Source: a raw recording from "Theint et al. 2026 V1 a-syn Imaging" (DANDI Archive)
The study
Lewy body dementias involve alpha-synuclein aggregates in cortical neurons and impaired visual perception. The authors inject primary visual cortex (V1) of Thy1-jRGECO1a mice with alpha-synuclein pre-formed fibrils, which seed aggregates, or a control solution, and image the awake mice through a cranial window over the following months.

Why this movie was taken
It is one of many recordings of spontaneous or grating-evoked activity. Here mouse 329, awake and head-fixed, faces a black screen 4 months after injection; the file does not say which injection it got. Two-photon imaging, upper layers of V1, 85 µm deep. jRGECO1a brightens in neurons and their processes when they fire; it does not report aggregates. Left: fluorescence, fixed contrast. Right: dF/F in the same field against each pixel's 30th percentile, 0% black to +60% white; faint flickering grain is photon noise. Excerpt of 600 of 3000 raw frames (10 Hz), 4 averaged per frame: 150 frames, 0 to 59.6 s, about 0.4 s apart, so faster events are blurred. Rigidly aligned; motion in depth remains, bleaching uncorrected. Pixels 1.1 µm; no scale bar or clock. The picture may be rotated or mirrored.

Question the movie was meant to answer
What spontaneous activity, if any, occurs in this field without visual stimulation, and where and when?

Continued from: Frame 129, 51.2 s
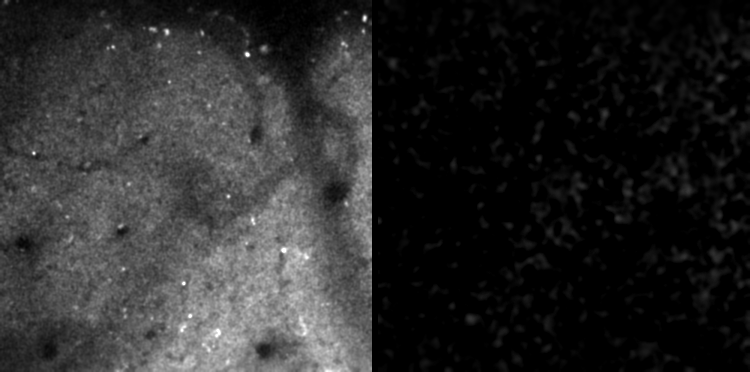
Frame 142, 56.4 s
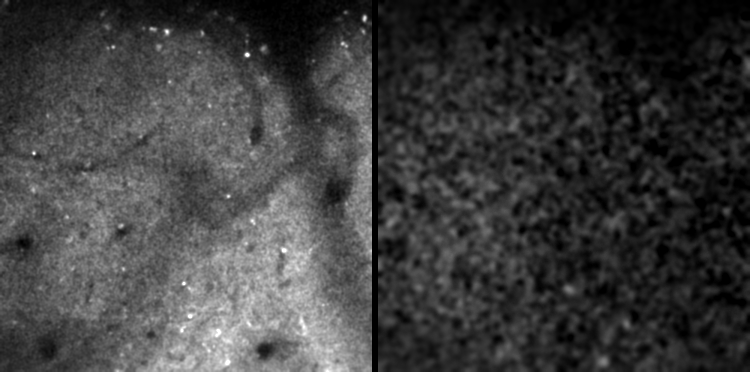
Three neurons probably fire within about a second here, giving the clearest evidence of spontaneous spiking in this field. At 52.8 s the triangular cell in the lower bright tissue lights up with thin processes from its ends, stays as bright at 53.2 s, then fades in place at 53.6 s. Its outline was already visible beforehand and remains at 54.8 s, so calcium entry explains this better than refocusing, and staying bright over two frames suggests continued spiking. The shape suggests a small pyramidal soma. At 53.2 s the speck-bearing cell nearby brightens by about a fifth, with the cell-shaped outline of its earlier transients.

At 53.6 s the left-hand cell between two small vessels becomes about 75% brighter relative to its surroundings, in the place where it fired at 39.6 s. Its ring, clearest as it fades at 54.0 s, suggests indicator-filled cytoplasm around a dim nucleus, favouring a soma over a dendrite; it is at baseline by 54.8 s.

The neuropil rises only weakly with these cells, is quiet at 54.8 and 55.6 s, then brightens broadly at 56.4 s, most on the left. Shared input is likely: the triangular cell keeps its usual contrast and the specks look as usual, so nothing points to a large depth shift.

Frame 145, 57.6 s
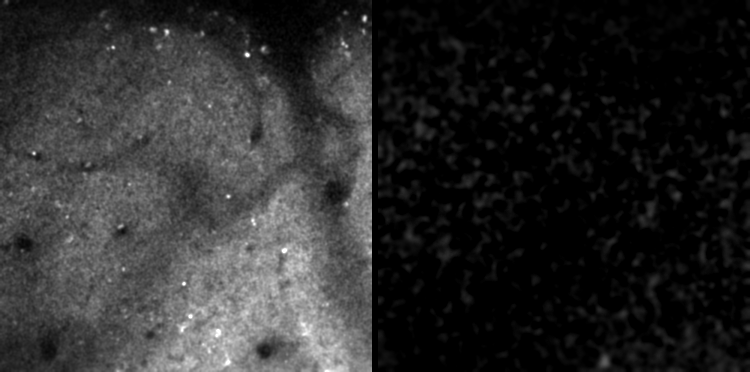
The neuropil completes the broad rise that began at 56.4 s: its shared signal peaks at 56.8 s, falls to about half by 57.2 s and is near baseline by 57.6 s. The rise is regional, strongest in the left-hand and upper tissue and much weaker beyond the large dark vessel. Common input could be driving many overlapping dendrites and axons there. The fall over about 0.8 s is slower than the indicator itself, so the drive probably wanes gradually.

The long left-hand vessel keeps its contrast and the fixed specks vary no more than usual at the peak, so this rise looks neural, like that at 16.8 s. The specks vary somewhat more at 57.2 and 57.6 s, so slight movement in depth may hasten the final drop.

Neither the ring-shaped cell nor the triangular cell visibly fires again. A wedge-shaped spot at the lower edge of the bright tissue is weakly raised from 56.4 to 57.6 s. It is about twice as wide as the fixed speck within it, so it may be a small neuron with a weak transient, but a focus change is not excluded.

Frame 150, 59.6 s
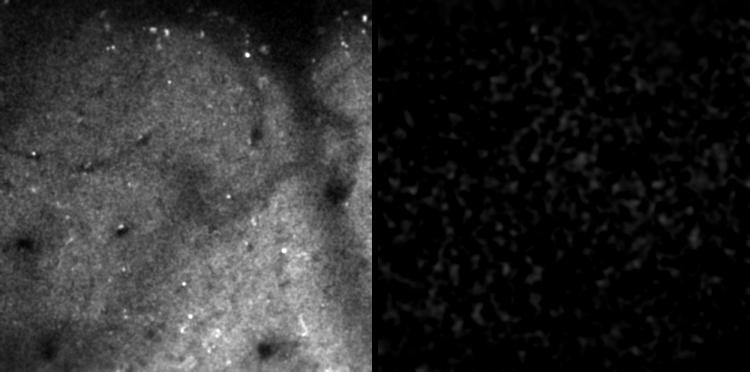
The neuropil ends the excerpt quiet. Its shared signal is almost absent at 58.0, 58.8 and 59.2 s, with only two faint rises: one at 58.4 s, mainly in the lower bright tissue and its flank, and one at 59.6 s, centred higher. The first comes and goes within single 0.4 s steps. That is possible for this fast indicator in Thy1 mice, so weak regional input and slight tilting in depth explain it about equally well. The second cannot be followed further. The darkness is probably exaggerated, because baseline fluorescence has sunk by about 6% over the minute, as bleaching or slow drift would do.

The small wedge-shaped spot at the lower edge stays weakly bright until 58.4 s and then disappears; it may be a small neuron, but its signal is weak. No other soma or dendrite clearly fires.

Over this minute, spontaneous firing is brief and scattered but not confined to one or two cells. The ring-shaped, triangular, pyramidal-like and two speck-bearing cells each brightened repeatedly in their own outlines, and a profile at the lower edge fired twice. Weak shared neuropil activity runs through the same period and mostly came without a measurable change in vessels or specks. Nothing here shows whether synuclein pathology shapes this pattern.

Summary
At 85 µm in V1, the tissue is mostly neuropil, whose jRGECO1a signal sums calcium entry in many fine dendrites and axons. When shared input or spiking opens calcium channels the signal rises, and clearance lets it fall, within a fraction of a second in Thy1-jRGECO1a mice (half-decay 110 to 180 ms, PMC6181368). Over this minute the neuropil wavered, with broad rises near 6.8, 16.8, 24.8, 29.6, 42.0, 44.8 and 56.8 s, up to about 20%, and quiet stretches near 10.4, 28.8, 31.6, 48.4 to 51.6 and 58 to 59.6 s. A baseline decline of about 6%, from bleaching or slow drift, exaggerates the late quiet. During strong rises the neuropil gained about 11%, whereas the fixed specks together gained about 1% and vessels kept their contrast, so most rises look neural. Shifts of a micron or two could still contribute, most plausibly at 30.0 s.

Against this background, several neurons brightened repeatedly in fixed places and cell-like outlines: a ring-shaped cell, a triangular cell, a pyramidal-like cell beside a vessel slit and two cells containing bright specks. Thin processes, such as the pair seen at 6.8 and 30.0 s, may have drifted through the plane.

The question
Spontaneous activity does occur, as brief, scattered transients in a handful of cells. In the left-hand tissue, the ring-shaped cell fired at 14.4, 39.2 to 40.0 and 53.6 to 54.0 s, and perhaps at 3.6 s. In the lower bright tissue, the triangular cell fired at 20.0, 40.0, 43.2 and 52.8 to 53.6 s; the pyramidal-like cell at 16.0, 25.2, 27.2 to 27.6 and 32.8 to 33.2 s; one speck-bearing cell at 3.6, 5.2, 28.0, 34.8 and 53.2 s; and another at 36.8, 40.4 to 40.8 and 41.6 s. A profile cut off by the lower edge fired at 45.2 and 46.0 s, an edge process at 15.6 and 39.6 s, and a body with thin processes around it at 41.2 s. A left-hand spot active at 5.2, 44.8, 46.8 and 49.2 s is less certain. Shared neuropil activity is likely; the rises at 16.8 and 56.8 s are the best cases. Onset times are limited to about 0.4 s. The movie cannot link activity to arousal or synuclein.

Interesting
1. Cell transients seemed to cluster: between 39.2 and 41.6 s the ring-shaped cell, an edge process, the triangular cell, a speck-bearing cell and a body beside the triangular cell fired in turn, and at 52.8 to 53.6 s the triangular, speck-bearing and ring-shaped cells did. They might share an input, but this was not tested against chance and confidence is low. Correlating all cells over the 3000 frames against time-shuffled traces would test it.

2. The cells' transients did not simply track the neuropil: the triangular cell brightened at 40.0 s as the neuropil collapsed, and the broad rise at 56.8 s recruited none of the main cells clearly. In V1 of other mice, coherent neuropil fluctuations are only weakly shared with cell bodies (PMC5519560). Local drive or inhibition could separate somatic spiking from shared input. Confidence is moderate. Fast volumetric imaging with a calcium-insensitive marker and pupil and running records would help.

3. Some bright specks lie inside cell outlines that brighten around them, as expected of unresponsive indicator in neuronal lysosomes (PMC4846379). Others line the border of the large dark vessel region or sit beside small vessels, and may be autofluorescent perivascular macrophages. Confidence is low for the latter; emission spectra and CD206 labelling, with comparison to unlabelled littermates, would distinguish them.

